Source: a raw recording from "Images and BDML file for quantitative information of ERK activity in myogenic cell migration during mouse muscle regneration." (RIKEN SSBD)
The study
Hindlimb muscle of live mice was injured with cardiotoxin and imaged by two-photon microscopy. Three days later, mice were imaged before and after injection of DMSO, a MEK inhibitor or a CDK inhibitor. The collection concerns ERK activity and migration of myogenic cells during regeneration.

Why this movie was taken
It is one recording of many, apparently the untreated baseline of a R26R-EKAREV/Pax7-CreERT2 mouse later given a CDK1 inhibitor (inferred from file names). No injection is recorded within it. Green: nuclei of Pax7-lineage myogenic cells (satellite cells and progeny) carrying EKAREV-NLS; CFP and FRET are summed, so brightness does not report ERK activity. Magenta: tdKeima in non-recombined cells, mainly myofibres. Channel identities are inferred, and both colours can include autofluorescence and bleed-through. Three frames, at 0, 5 and 10 min, from a longer session; 0.795 µm per pixel, field about 500 µm wide. Each frame projects an 80 µm stack (green maximum, magenta mean), so depth is lost. Sideways drift was corrected; depth drift and tissue deformation remain, so nuclei can fade, appear or shift together. The brightest objects may saturate.

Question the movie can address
Do the positions and shapes of myogenic nuclei change over 10 min before treatment, and if so, how?

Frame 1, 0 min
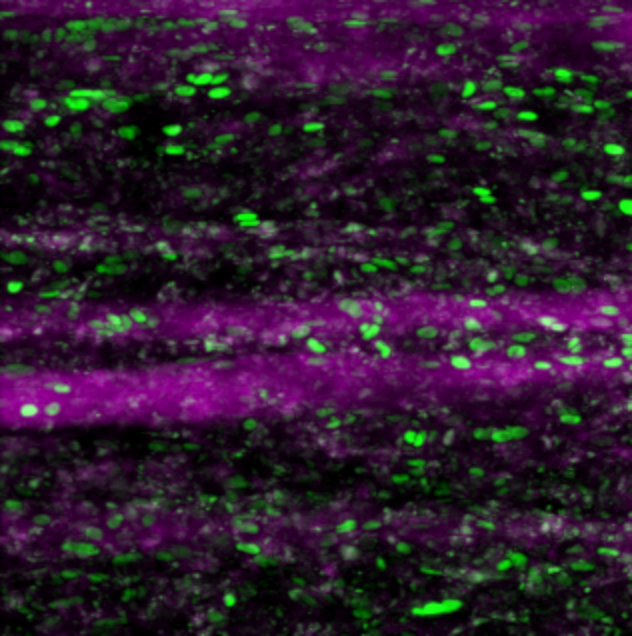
This hindlimb muscle is rebuilding itself three days after cardiotoxin destroyed many of its fibres. Muscle satellite cells, normally quiescent between a fibre and its basement membrane, are activated by such injury; in other work their progeny proliferate, migrate along the leftover basement-membrane tubes ("ghost fibres"), then differentiate and fuse into new fibres. EKAREV-NLS marks the nuclei of this Pax7 lineage, while tdKeima marks non-recombined cells, chiefly myofibres. ERK signalling is linked to motility and proliferation, and CDK1 drives entry into mitosis; this untreated baseline asks how much nuclei move or change shape in 10 minutes before CDK1 is inhibited.

The tissue now looks partly cleared and heavily repopulated. Only a few continuous tdKeima-rich bands remain, probably surviving fibres, separated by dim, speckled territory that likely holds fibre remnants and infiltrating cells. Myogenic nuclei are scattered throughout, many of them oval and elongated parallel to the fibres, as expected if the old scaffold confines the cells. Some lie in rows or close pairs, which could be recent daughters, neighbours sharing a tube, or cells overlapping in depth. Nuclei over the bands may lie on, inside or merely above or below those fibres. Alignment suggests a migration axis, but one frame cannot show movement.

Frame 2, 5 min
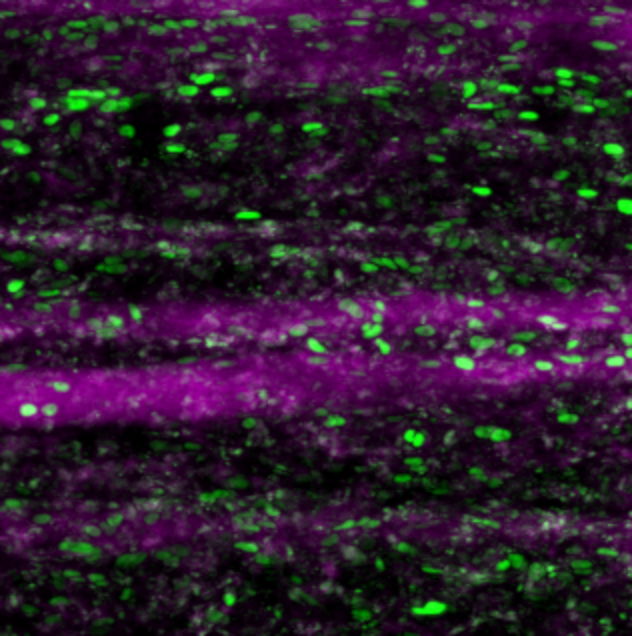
Most myogenic nuclei hold their place over these five minutes: the rows and clusters beside and over the surviving fibres keep their order, and the typical recognisable nucleus lies within 1 to 2 µm of where it was. In other work these progenitors crawl along damaged fibres at about 28 µm per hour on average (PMC12917047), so only 2 to 3 µm would be expected here. In the brightest fibre band, one nucleus of a pair has drawn roughly 2 µm closer to its neighbour along the fibre axis, and a nucleus on that fibre's upper edge has shifted about 3 µm along it. Either could be migration, but local tissue deformation could do the same.

Several close pairs now appear as one nucleus. Conversely, two single nuclei between the fibres, about 75 µm apart, have each gained a copy displaced by the same 10 µm or so along the fibre axis. Nuclei do not normally merge even when myoblasts fuse, and two unrelated cells would hardly divide with the same offset, so tissue movement during stack acquisition probably doubled them, though a partner may also have left the imaged depth. My earlier suggestion of recent daughters is therefore weaker for such pairs. One long bright nucleus is shorter because a lobe at one end is gone, so it was probably overlapping nuclei or copies. No division is clearly visible.

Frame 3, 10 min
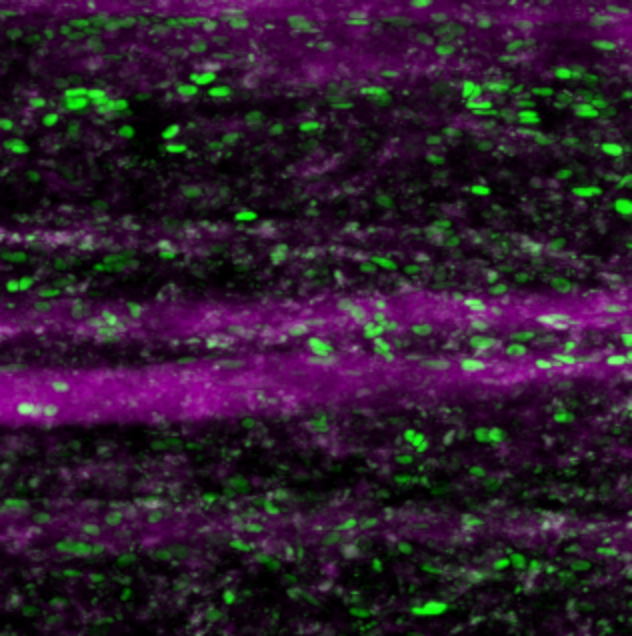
The myogenic population still largely holds its place: rows of nuclei beside the surviving fibres keep their order and long axes, with no clear collective migration. The clearest individual change is on the upper edge of the brightest fibre, where a nucleus has moved about 6 µm farther along the axis in the direction it took before, while the tdKeima texture around it shifted by less than 1 µm. That may be a crawling cell, although a brief tissue movement while its depth was being scanned could shift it as much. The pair inside that fibre is farther apart again by about 2.5 µm, but this time the other partner moved, and a dim object has appeared between them. Tissue motion or overlap explains this better than migration.

Several single nuclei now look double, including some lying side by side across the fibre axis, while nuclei that doubled between the fibres at 5 min are single again. Division is a poor explanation for most: an NLS reporter normally disperses when the nuclear envelope breaks down, and daughters would start small, whereas many of these copies are nearly full-sized and parallel. Breathing or muscle movement during stack acquisition probably duplicated them. Near the left edge, one nucleus has become two, end to end, each nearly as wide as the original and together covering much more area. The original still held its reporter 5 minutes ago, too recently for a whole mitosis and reporter re-import, so a neighbour entering view, or a copy, is likelier than division.

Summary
Three days after cardiotoxin, this muscle is between clearance and rebuilding. Known biology from other work is that satellite cells activate, proliferate, crawl along leftover basement-membrane tubes, then fuse into new fibres. At 0 min, Pax7-lineage nuclei carrying EKAREV-NLS already fill the space around a few surviving tdKeima-rich fibres, mostly elongated along the fibre axis, as confinement by old tubes would produce.

From 0 to 10 min the population largely held its place, with no collective migration: about three quarters of the brighter recognisable nuclei ended within 3 µm of their start. One nucleus on the upper edge of the brightest fibre shifted about 9 µm along the axis, mostly between 5 and 10 min, while the fibre texture around it moved by less than 1 µm. Both its ends advanced, so elongation or doubling alone does not explain the shift. Several pairs merged or appeared at 5 and 10 min, probably through tissue motion. No division is convincingly seen; a nucleus near the left edge that became two at 10 min was still intact at 5 min, too late for a complete mitosis. ERK activity cannot be read here.

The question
The movie answers partly. The typical brighter nucleus moved about 2 µm over the three frames, while the mean speed reported for these cells in live muscle, 28.5 µm per hour (PMC12917047), would give about 5 µm. The nucleus described above is the best candidate for individual migration. Two bright nuclei about 50 µm apart below that fibre each moved roughly 5 to 6 µm the opposite way while dimmer neighbours stayed, so they could be migrating or sharing a shift at one depth. Caution is needed throughout, because two nuclei doubled by about 10 µm along the axis at 5 min and were single again at 10 min, so motion within one stack can match any of these displacements. Apparent shapes changed too: a long bright nucleus far below the fibres shortened from roughly 40 to 28 µm by 5 min and stayed short, having lost a lobe at one end. Motion during acquisition or lost overlap explains this better than remodelling. Three depth-projected frames cannot establish migration rates or true shape change.

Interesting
1. Two neighbouring myogenic nuclei within the brightest fibre band look rounded throughout, apart from overlap at 10 min, while a third beside them and those along the fibre's edge are as elongated as nuclei between fibres. The rounded pair could be newly fused myonuclei, or cells overlying the fibre. Low confidence. Original z-slices, with laminin, dystrophin and PCM1 staining, would place them inside or outside the fibre.

2. Nuclei form a long end-to-end row beside the uppermost fibre throughout. This could be a file of cells sharing one tube, or a nascent myotube. The row is clear; its meaning is uncertain. Laminin and membrane labelling, with embryonic myosin staining, would separate the two.

3. The candidate movers travel in opposite directions along one axis. Tubes may guide migration without imposing a direction; in live injured muscle, myogenic cells do migrate fairly straight along the damaged fibres (PMC12917047). Confidence is low, since only displacement in a projection was seen. Faster, motion-gated 3D tracking with imaged collagen would test it.

